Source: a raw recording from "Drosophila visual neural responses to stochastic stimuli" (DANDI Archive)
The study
The authors alter ion channel expression, or block synaptic output, in single cell types of the fly's motion-detection circuit, and image neurons during visual stimulation to ask how input timing relates to speed tuning. T4 (light edges) and T5 (dark edges) are the direction-selective cells.

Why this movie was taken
It is one of many recordings, collected to compare control and manipulated flies. Going by its label (T4T5_GC6f_Tm3), this female is a genetic control: Tm3 driver, no manipulation. It was not chosen for what it shows and may be uneventful. Two-photon imaging (930 nm) of the optic lobe in a living fly; T4 and T5 express GCaMP6f, brighter when calcium rises. Left: fluorescence, fixed contrast. Right: dF/F against each pixel's 25th percentile in this clip, -52.4% (black) to +357.8% (white), dim pixels damped. The clip covers 0-59.69 s, the first 780 of 12762 raw frames, 4 averaged per frame (about 0.31 s; assumes 13 Hz, though a header says 3 Hz). Smoothed; apparently already motion-corrected, so black margins and jumps can occur; bleaching uncorrected. Stimulus and its timing not stored; stripes or uniform flicker are probably stray stimulus light. Scale unknown; orientation may be rotated or mirrored. No structures are labelled.

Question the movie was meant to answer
Does T4/T5 calcium fluorescence change during this minute in a control fly, and if so where and when?

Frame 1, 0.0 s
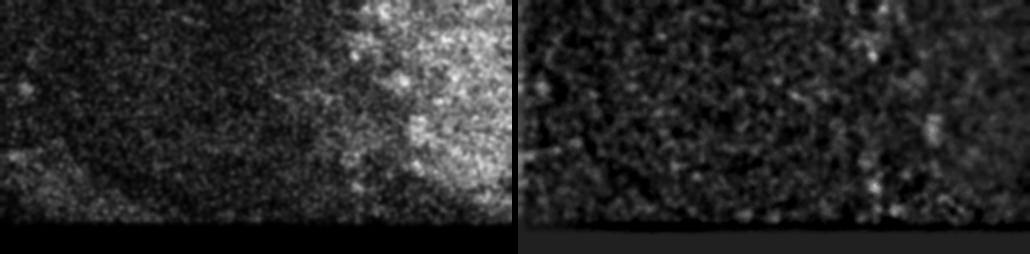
T4 and T5 neurons compute the direction of local visual motion by comparing signals from neighbouring points in space that arrive with different time courses. In earlier work, T4 dendrites in the medulla collect light-edge signals, with fast central excitation from Tm3 and Mi1, while T5 dendrites in the lobula collect dark-edge signals; both send axons to the lobula plate, where four layers represent four directions of motion (PMC7069908). Altering an input cell could therefore shift speed tuning; this fly carries the Tm3 driver without the manipulation, so its T4/T5 cells should report the unaltered circuit.

GCaMP6f marks a dense mass along one side of the field, with rounded clumps at its border. It could be packed T4/T5 cell bodies or dense neuropil; this frame does not decide. The broad dim region beside it may still hold T4/T5 neurites, because GCaMP6f is dim at low calcium: brightness reflects indicator amount and resting calcium together. A fainter patch lies at its far edge. Only a few small spots at the dense border are raised, possibly local calcium. The close-up falls in the dim tissue, where the speckle is mostly photon noise. No coordinated response is evident yet.

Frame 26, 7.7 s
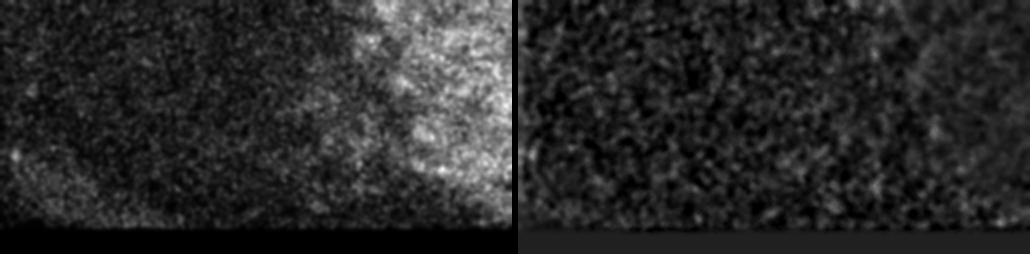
The T4/T5 population stays near resting calcium for these first seconds, with no rise shared across the dense tissue and no motion response sweeping through the dim tissue. A small spot in the far patch brightens sharply at about 1.2 s and again at 2.8 s, alongside faint patches at the dense border, but all have faded by 3.7 s. GCaMP6f signals decay over roughly a tenth to most of a second (PMC5138832), so brief calcium entry into a few neurites could look like this.

Brain movement explains it better. At both flashes the dense tissue is displaced sideways, and it returns abruptly at about 3.1 s, when the spots weaken. The border clumps sharpen, blur and reappear over the same interval. That weakens my earlier suggestion of local calcium in the border spots.

The movement alone brings no bright clump or long neurite into the dim tissue. The quiet cells suggest little effective visual drive, in keeping with a light level that barely changes, though stimulus timing is unknown.

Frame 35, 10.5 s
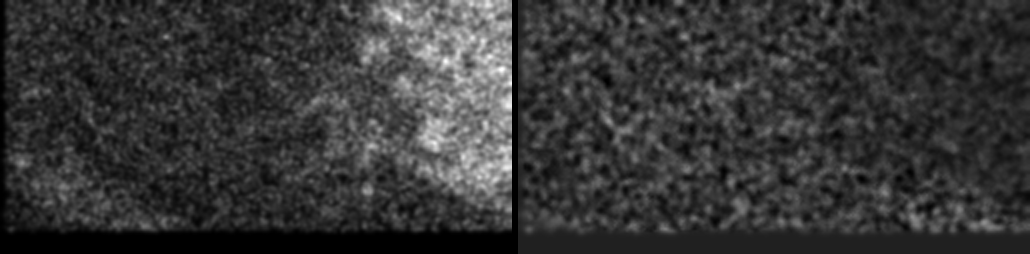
The T4/T5 population still shows no clear calcium response, but the light reaching the detector begins to change. From about 9.2 s the same extra signal is added to every part of the field: it lifts the dim tissue by nearly half by 10.5 s, and the bright dense tissue by only about a tenth because the latter starts so much brighter. T4/T5 calcium should rise where their processes lie, and out-of-focus fluorescence should follow labelled tissue, so a uniform addition fits stray stimulus light far better. The visual display is therefore probably becoming brighter.

A thin oblique line becomes faintly visible in the dim tissue at 10.5 s, probably a single neurite or small bundle. Weak calcium entry or a small change of focus could both bring it out, and it is barely above the noise.

Small spots in the far patch and at the dense border continue to fade and return, as they did during the sideways movements of the first seconds, so brain movement remains the likelier cause there.

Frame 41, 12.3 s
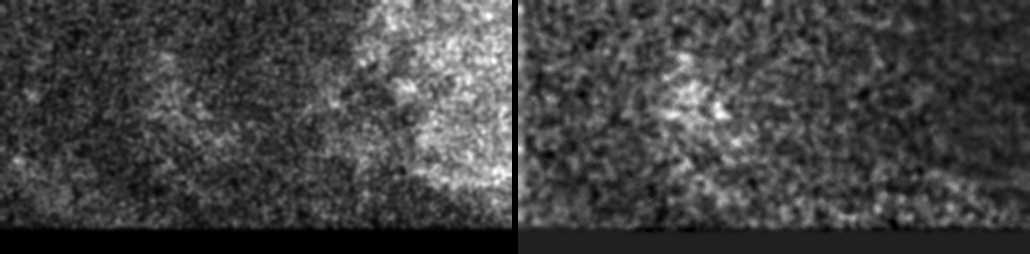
T4/T5 neurites now respond in sequence across the dim tissue, as a visual edge crossing their receptive fields would make them do. A compact clump appears near the dense border at 10.8 to 11.1 s, then progressively farther away, becoming brightest at 12.0 s with a rise of roughly three times the local resting fluorescence, and spreading into a broader patch by 12.3 s. Optic-lobe columns are arranged retinotopically (PMC6361130), so neighbouring columns should light up one after another while earlier ones fall dark within the decay time of GCaMP6f.

The stray-light level climbs throughout, so the stimulus is probably a light edge brightening the display, and T4 the likelier responder. Other flies given this experiment show travelling clumps at nearly the same time in their recordings, which favours a visual response. Brain movement explains it less well: the tissue shifts no more than it did in the first seconds, when no clump appeared.

The dense tissue gains only the same absolute light as everywhere else, with no clear shared calcium rise.

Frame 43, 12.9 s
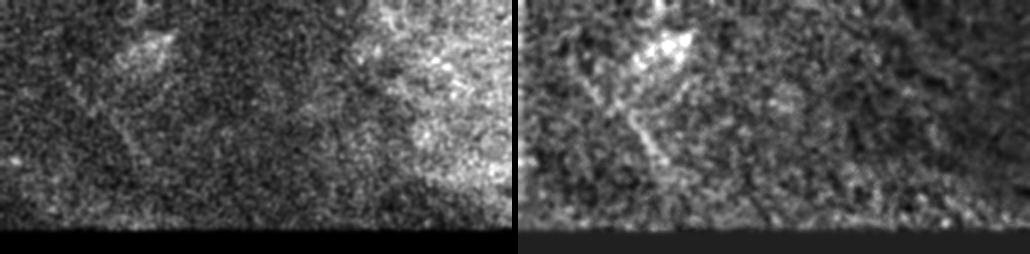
The T4/T5 response continues across the dim tissue and reaches its strongest point of this pass. A compact bright clump at 12.6 s, raised roughly fourfold over local resting fluorescence, lies beyond the patch of 12.3 s and gives way by 12.9 s to an elongated, tapered one slightly farther along. Successive columns of terminals responding as an edge moves on would produce both the shift and the change of outline; no neurite has to move or remodel.

A thin oblique process lights up beside the clump at 12.6 s and is traceable farther by 12.9 s, with a faint possible branch at its bend. It is probably an axon or small bundle belonging to active T4/T5 cells, filling with calcium at about the same time as the clump. The line seen faintly at 10.5 s may be the same kind of fibre.

The stray light is still rising, in keeping with a brightening display. The dense tissue gains a similar absolute amount, so it shows no response of its own beyond small spots at the level of its noise and movement.

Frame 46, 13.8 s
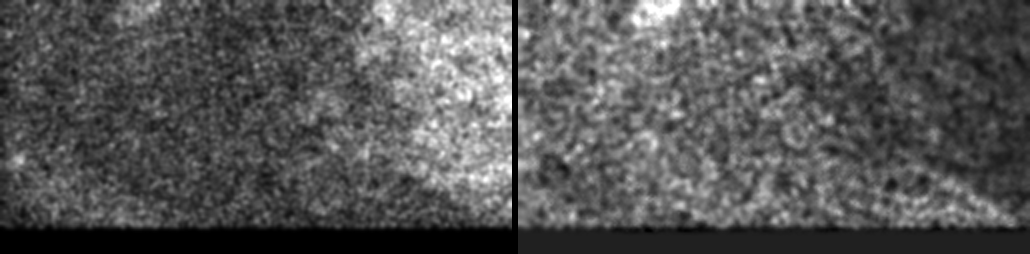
The T4/T5 response fades where it was and reappears farther along. The clump dims in place by 13.2 s and is gone by 13.5 s, a fall over about half a second that GCaMP6f decay allows once an edge has left a column's receptive field. The oblique neurite beside it is already untraceable at 13.2 s. At 13.8 s a compact bright clump lies at the edge of the field, beyond the earlier one on the same path, so the activity is probably continuing into columns that are only partly in view.

The gap at 13.5 s could mean that the columns between respond weakly or lie outside the imaged plane; the image margin also shifts then, so movement may hide part of the signal. The small spot in the far patch survives throughout, as fixed labelled tissue should.

Stray light has kept climbing and now more than doubles the brightness of the dim tissue. The dense tissue gains about the same absolute amount, and shows no separate shared calcium rise.

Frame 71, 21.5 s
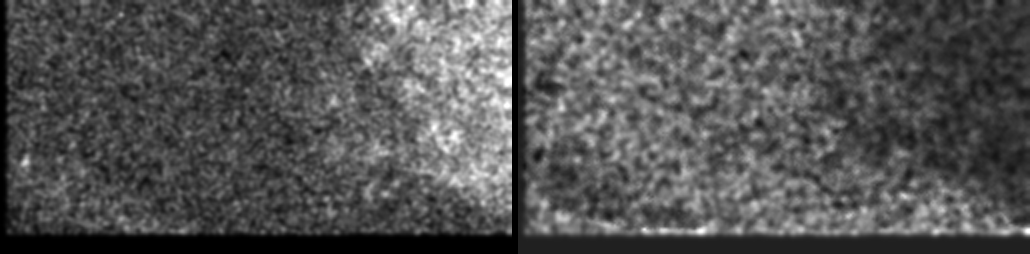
The T4/T5 response ends and the cells fall quiet while the display probably stays bright. The clump at the field's edge is strongest at 14.2 s, weakens at 14.5 s and is gone by 14.8 s, the last sign of the activity that crossed the dim tissue. For about six seconds afterwards no bright clump or neurite stands out.

Throughout this interval the added light holds a plateau. It lifts every tissue by almost the same absolute amount, more than doubling the dim tissue and raising the dense tissue by about 30%, and it starts to fall near 21 s. Neither T4/T5 calcium nor defocus should be so uniform, so stray stimulus light is the best explanation. Silence under steady light fits cells tuned to motion: in other control flies T4 and T5 hardly responded even to full-field flashes (PMC13211874).

Small border clumps and the far patch's spot change prominence, probably with slight drift of the brain. The raised streaks beside the image margins are registration effects, not calcium.

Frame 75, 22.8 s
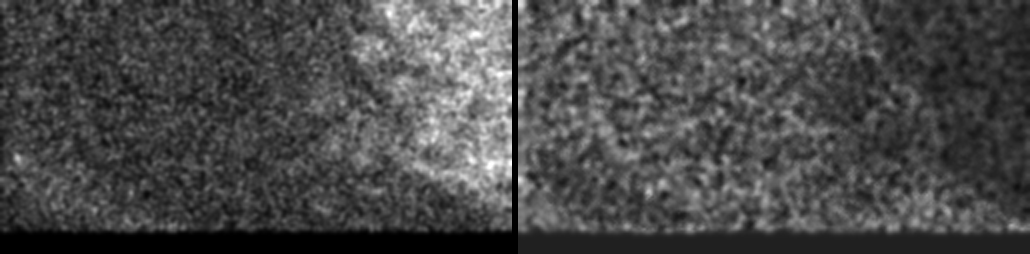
The T4/T5 population stays quiet while the light falls. Between 21.5 and 22.8 s all tissues lose a similar absolute amount of signal; the loss looks clearest in the dim tissue only because little else is bright there. A dimming display explains this, whereas a decline in T4/T5 calcium should be confined to their own processes. If a dark edge has begun to cross the display, its light has dropped before any column in view responds, which would be expected if it has not yet reached their receptive fields.

Slight brain movement probably accounts for the local changes. A compact clump at the dense border stands out at 21.8 s and becomes less distinct by 22.5 s, and a raised patch just outside another stretch of that border is clearest at 22.2 s, then weakens. Local calcium entry is possible, but neither spreads or travels, and the far patch's spot shifts with the image margin by 22.8 s.

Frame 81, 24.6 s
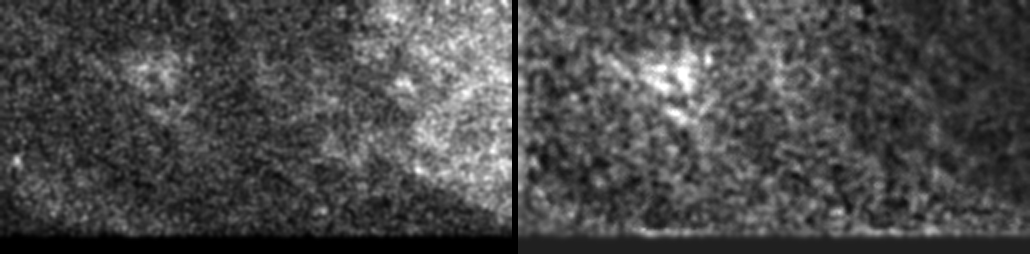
T4/T5 neurites respond again, in the same order across the dim tissue as at 10.8 to 13.8 s. Activity begins beside the dense border at 23.1 to 23.4 s. At 23.7 s a very bright clump, smaller beads and a long oblique neurite light up together; by 24.0 s the clump persists, a neighbouring line farther out is active, and a bead lies beyond the clump. By 24.3 s the activity has moved farther away, and at 24.6 s a broad patch occupies nearly the place that responded at 12.3 to 12.6 s.

The repeat along one path, about 12 s later, fits another edge moving the same way over a retinotopic map. Light is now falling rather than rising, so this is probably a dark edge and T5 a likelier source. The bright clump beside the border was not active in the first pass, so a second group of terminals, perhaps another layer, may prefer this edge.

The neurite's sideways shift needs no tissue movement: adjacent axons firing in turn would give it. The dense tissue has no shared response.

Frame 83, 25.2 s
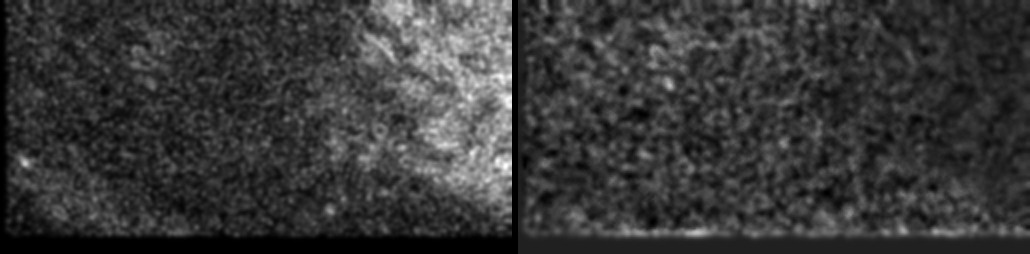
The T4/T5 response moves on and fades. At 24.9 s the active patch lies slightly farther from the dense tissue than at 24.6 s, uneven in outline and with a separate bead on its far side; by 25.2 s only faint remnants are left. A fall this fast is within reach of GCaMP6f decay once the stimulus has left these columns, and the forward step before the fade is what a moving edge predicts. Individual terminals of different cells need not respond equally, which would make the patch uneven.

The light level drops steeply over the same frames, everywhere by about the same absolute amount, so the display is probably darkening as the edge advances.

A thin raised line follows the dense border at 24.9 s and weakens by 25.2 s, and a fine oblique streak sharpens just inside it. These are probably small displacements of a bright boundary. They are much weaker than the response in the dim tissue, and the spot in the far patch stays in view.

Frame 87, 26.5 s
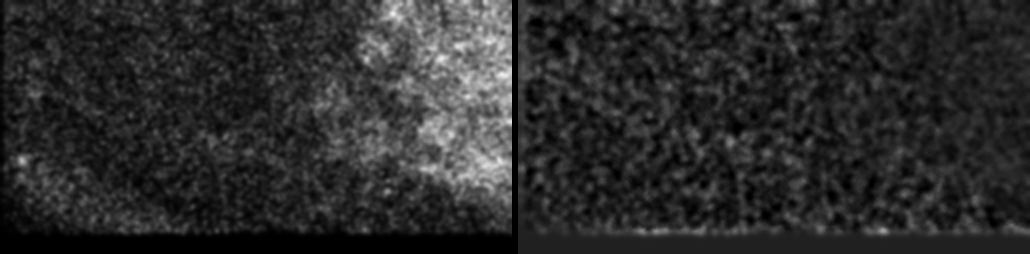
The T4/T5 response reaches the last columns in view and ends. A faint patch re-forms at 25.8 s, farther along the path already followed, and a compact bright clump stands at the field's edge at 26.2 s, gone by 26.5 s. A clump occupied nearly the same edge at 13.8 s. The interval of about 12 s matches that between the earlier parts of the two passes, so activity has probably swept the same retinotopic path at a similar pace. A recurring body movement would be unlikely to keep such timing while following both a rise and a fall of stimulus light.

The light has returned almost to its opening level by 26.5 s, in dense and dim tissue alike, as a dark edge completing its crossing would leave it. The dense tissue shows no separate shared change.

The far patch's spot dims at 26.2 s and partly recovers, and a rounded clump stands out briefly at the dense border; slight focal drift can explain these.

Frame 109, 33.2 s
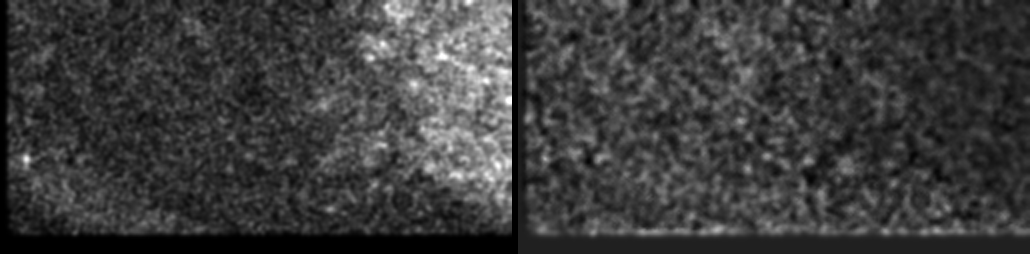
The T4/T5 population stays quiet for five to six seconds, from 26.8 s to about 32 s, while the light remains at its low level. T4/T5 cells facing an unchanging dark display should be near rest, so this silence needs no fault in the circuit.

From about 32.0 s light is added again across dense and dim tissue alike, and at 32.6 s a small clump brightens at the far edge of the dim tissue, close to where activity left the field at 13.8 and 26.2 s. Only a weak patch is left there at 32.9 and 33.2 s. It is much weaker than the earlier responses. If it is another visual response, it begins at the end of the path rather than beside the dense tissue, as it would if a light edge were now moving the opposite way.

Small beads in the dense tissue and the far patch's spot sharpen at 33.2 s. Calcium in single cells could brighten them, but slight refocusing is likelier.

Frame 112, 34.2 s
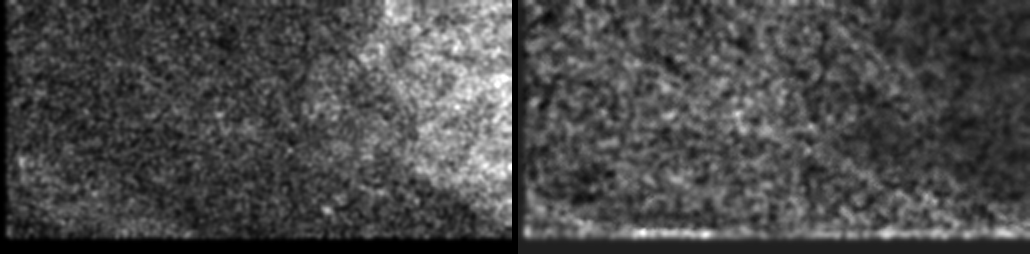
Weak T4/T5 activity probably moves into the dim tissue from its far edge. A faint oblique patch at 33.5 s lies near the clump of 32.6 s, a weaker one at 33.8 s lies farther in, and by 34.2 s scattered patches lie nearer the dense tissue. Each is barely above the noise, but together they trace the earlier path backwards, as columns would respond to an edge moving in reverse. Light keeps rising, which would make it a light edge; T4 cells driven against their preferred direction, or few cells of the right layer in this plane, could make the response so weak.

The added light raises dense and dim tissue by the same absolute amount, so it is stray stimulus light rather than a calcium signal.

At 34.2 s thin raised lines trace the dense border and the edge of the paler tissue beside it, while the beads inside the dense tissue lose definition and the far patch's spot fades. Displaced boundaries would leave such outlines, so slight brain movement probably accompanies the response.

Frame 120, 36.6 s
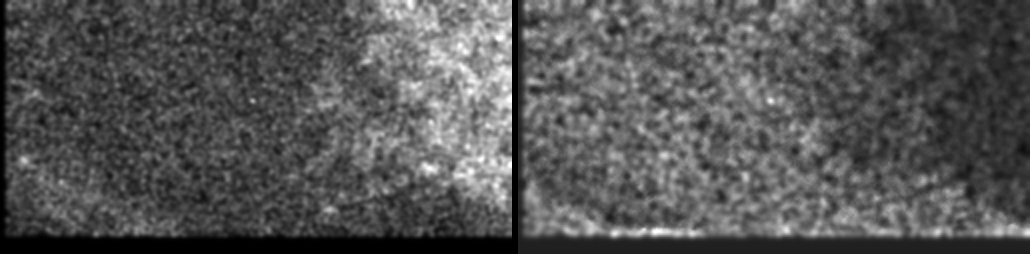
A small group of T4/T5 processes beside the dense tissue responds briefly, probably as the weak reversed activity reaches the near end of its path. A faint patch at 34.5 s lies a little closer to the dense tissue than those of 34.2 s, and at 35.1 s a compact clump in the paler border tissue brightens to about twice its resting level. It stays in place at 35.4 s and is lost by 35.7 s, a time course GCaMP6f allows. Refocusing of a fixed bead cannot be excluded, because a bead inside the dense tissue also sharpens at 35.1 s.

The added light climbs further, to nearly its earlier plateau by 36.6 s. It is equal across the field in absolute terms, so the dense tissue is above rather than below its starting level, although the same addition is a small fraction of so bright a signal.

The far patch's spot is clear again from 35.7 s, and different border clumps stand out at 36.6 s, in keeping with slow drift.

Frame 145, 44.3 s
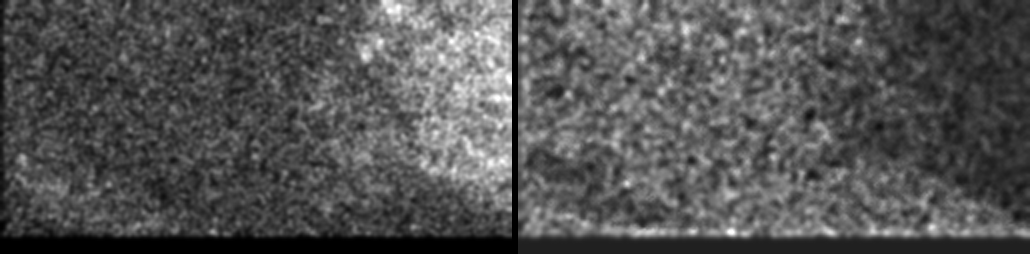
The T4/T5 population is quiet again for almost eight seconds while the display probably stays bright. Light holds its plateau from about 37 s and only starts to fall near 44 s. It raises all tissues by nearly the same absolute amount, about 30% of the dense tissue's resting signal and more than the whole of the dim tissue's. As at 15 to 20 s, steady light brings no travelling clump and no lit neurite, which fits motion-selective cells that need a moving edge.

The sharp events are tiny specks in the dim tissue, for example at 37.8 and 42.5 s. Each lasts a single frame and is only a few recorded pixels wide, far more compact than the responding clumps. A detector event fits best; a very brief signal in one fine neurite is possible but cannot be tested here.

Slow brain drift probably continues: the far patch's spot fades and returns, and border clumps lose and regain definition, standing out again at 44.3 s.

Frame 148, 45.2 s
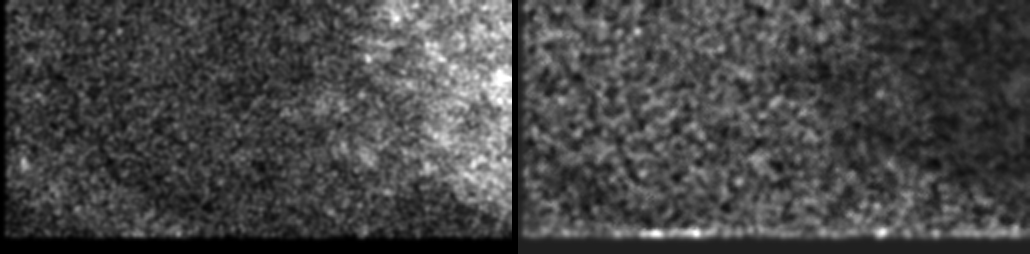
T4/T5 neurites begin to respond at the far end of the path as the light falls again. At 44.6 s an irregular, branched clump brightens at the edge of the dim tissue, raised roughly threefold, close to where activity left the field at 13.8 and 26.2 s and where a weak clump started at 32.6 s. It fades in place at 44.9 s and is lost by 45.2 s, as GCaMP6f would after a short burst. Falling light points to a dark edge, and the starting place suggests the reverse direction.

A bright cluster inside the dense tissue rises with it, peaking at 44.9 s about 40% above its local level after the light change is removed, and persisting at 45.2 s. Its gradual fade makes calcium in a few labelled processes or cell bodies likely, though refocusing could contribute.

A second speck near the far patch's spot and rearranged border clumps show that some tissue movement continues. The fall in light is shared by dense and dim tissue, as a darkening display would produce.

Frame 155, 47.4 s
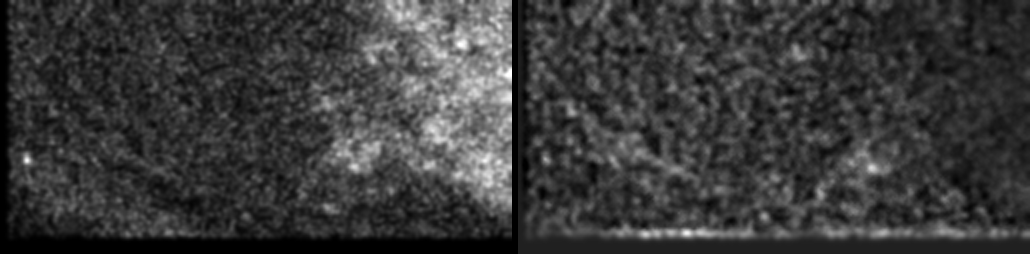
T4/T5 activity now crosses the dim tissue in the reverse order, toward the dense border. A faint patch near the far edge at 45.5 s gives way to a short oblique streak and a separate clump at 45.8 s and to beads farther in at 46.2 s, along two parallel tracks. By 46.5 s activity gathers nearer the dense tissue, and at 46.8 s bright lobed clumps lie beside its border while a long thin neurite lights up across the dim tissue. At 47.1 s a compact clump and part of the neurite remain, and by 47.4 s both are fading.

Near 24 s the border clump and neurite came first and the edge clump last, also while light fell. A dark edge moving the opposite way over the same retinotopic columns explains the reversal, with T5 the probable source. The two tracks may be terminals in different lobula plate layers, which serve different directions.

Small sideways shifts continue but do not reverse with the activity. The dense tissue shows no shared response.

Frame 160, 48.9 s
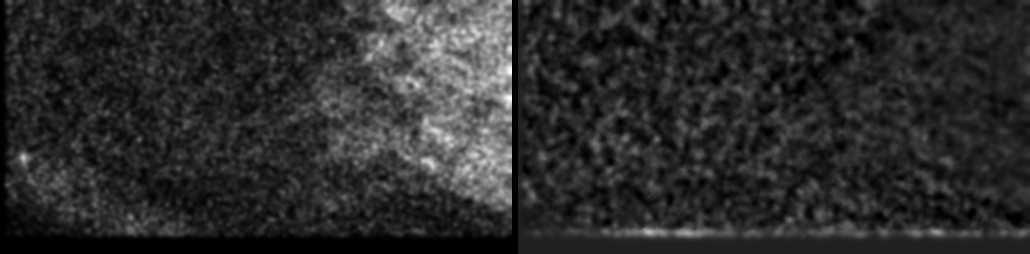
The T4/T5 response dies away after reaching the dense border. The last trace of the active neurite, a faint oblique streak toward the far patch, weakens at 47.7 s and cannot be followed by 48.0 s. The raised clump beside the dense tissue fades over 47.4 to 47.7 s, leaving only a thin curved outline of the paler tissue, which is then lost. Loss over a few tenths of a second fits GCaMP6f decay in cells that the edge has passed.

The light keeps falling and is nearly back to its low level by 48.9 s. Dense and dim tissue lose about the same absolute amount, so this is the display darkening rather than a fall in T4/T5 calcium. That the light goes on falling after the last column in view has responded suggests that the edge is crossing parts of the display these cells do not see.

The far patch's spot nearly disappears at 48.0 to 48.3 s and returns from 48.6 s, so slight focal drift continues.

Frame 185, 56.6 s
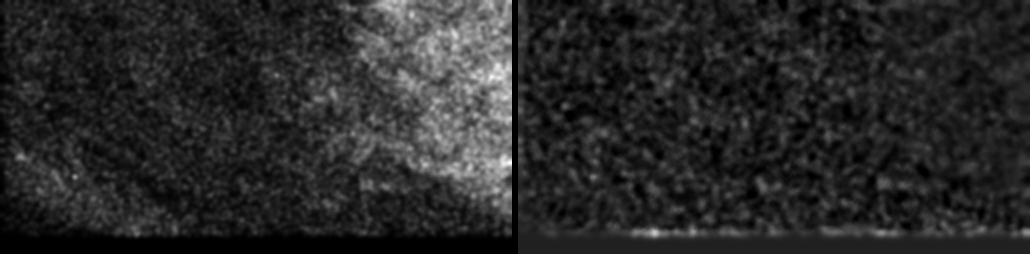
The T4/T5 population spends nearly eight more seconds without a travelling response. The light stays at its low level, so the cells probably face a dark, unchanging display and remain near resting calcium. The same quiet followed the darkening at 26.5 s.

The clearest local change is at 51.4 s, when two compact beads stand out in the dim gap beside the dense tissue, where only a speck was visible at 50.2 s. Both are lost by 52.9 s. A thin raised line lies along the dense border and a fine neurite sharpens inside it at the same moment, so a small focal shift is likelier than calcium entering two neurites, though GCaMP6f could also decay within that gap. Unlike the earlier responses, the beads have no successor farther along.

Slow drift probably continues: the far patch's spot weakens and border clumps soften. The dense tissue, allowing for light, is roughly a tenth dimmer than at the start, which bleaching or focal drift would explain as well as lower resting calcium.

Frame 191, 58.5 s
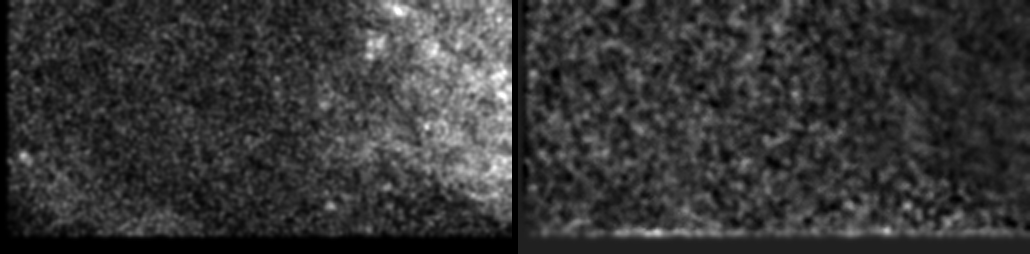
The T4/T5 population is still quiet as the light begins to rise again. From about 57.5 s, and clearly by 58.2 s, every tissue gains a similar absolute amount; the increase looks larger in the dim tissue because it starts so low. This is how the rises near 9.5 and 32 s began, so the display is probably brightening once more, perhaps with a new light edge that has not yet reached the columns in view. No bright clump or lit neurite appears before 58.5 s, and the dense tissue has no shared calcium rise of its own.

A slight focal shift probably accompanies the change. Border clumps and beads inside the dense tissue are crisper at 58.5 s, a small bead stands out in the dim gap beside it, and the image margin moves. The far patch's spot, faint at 56.6 s, is clear at 56.9 s and remains traceable. Calcium in single processes cannot be excluded, but these spots do not travel.

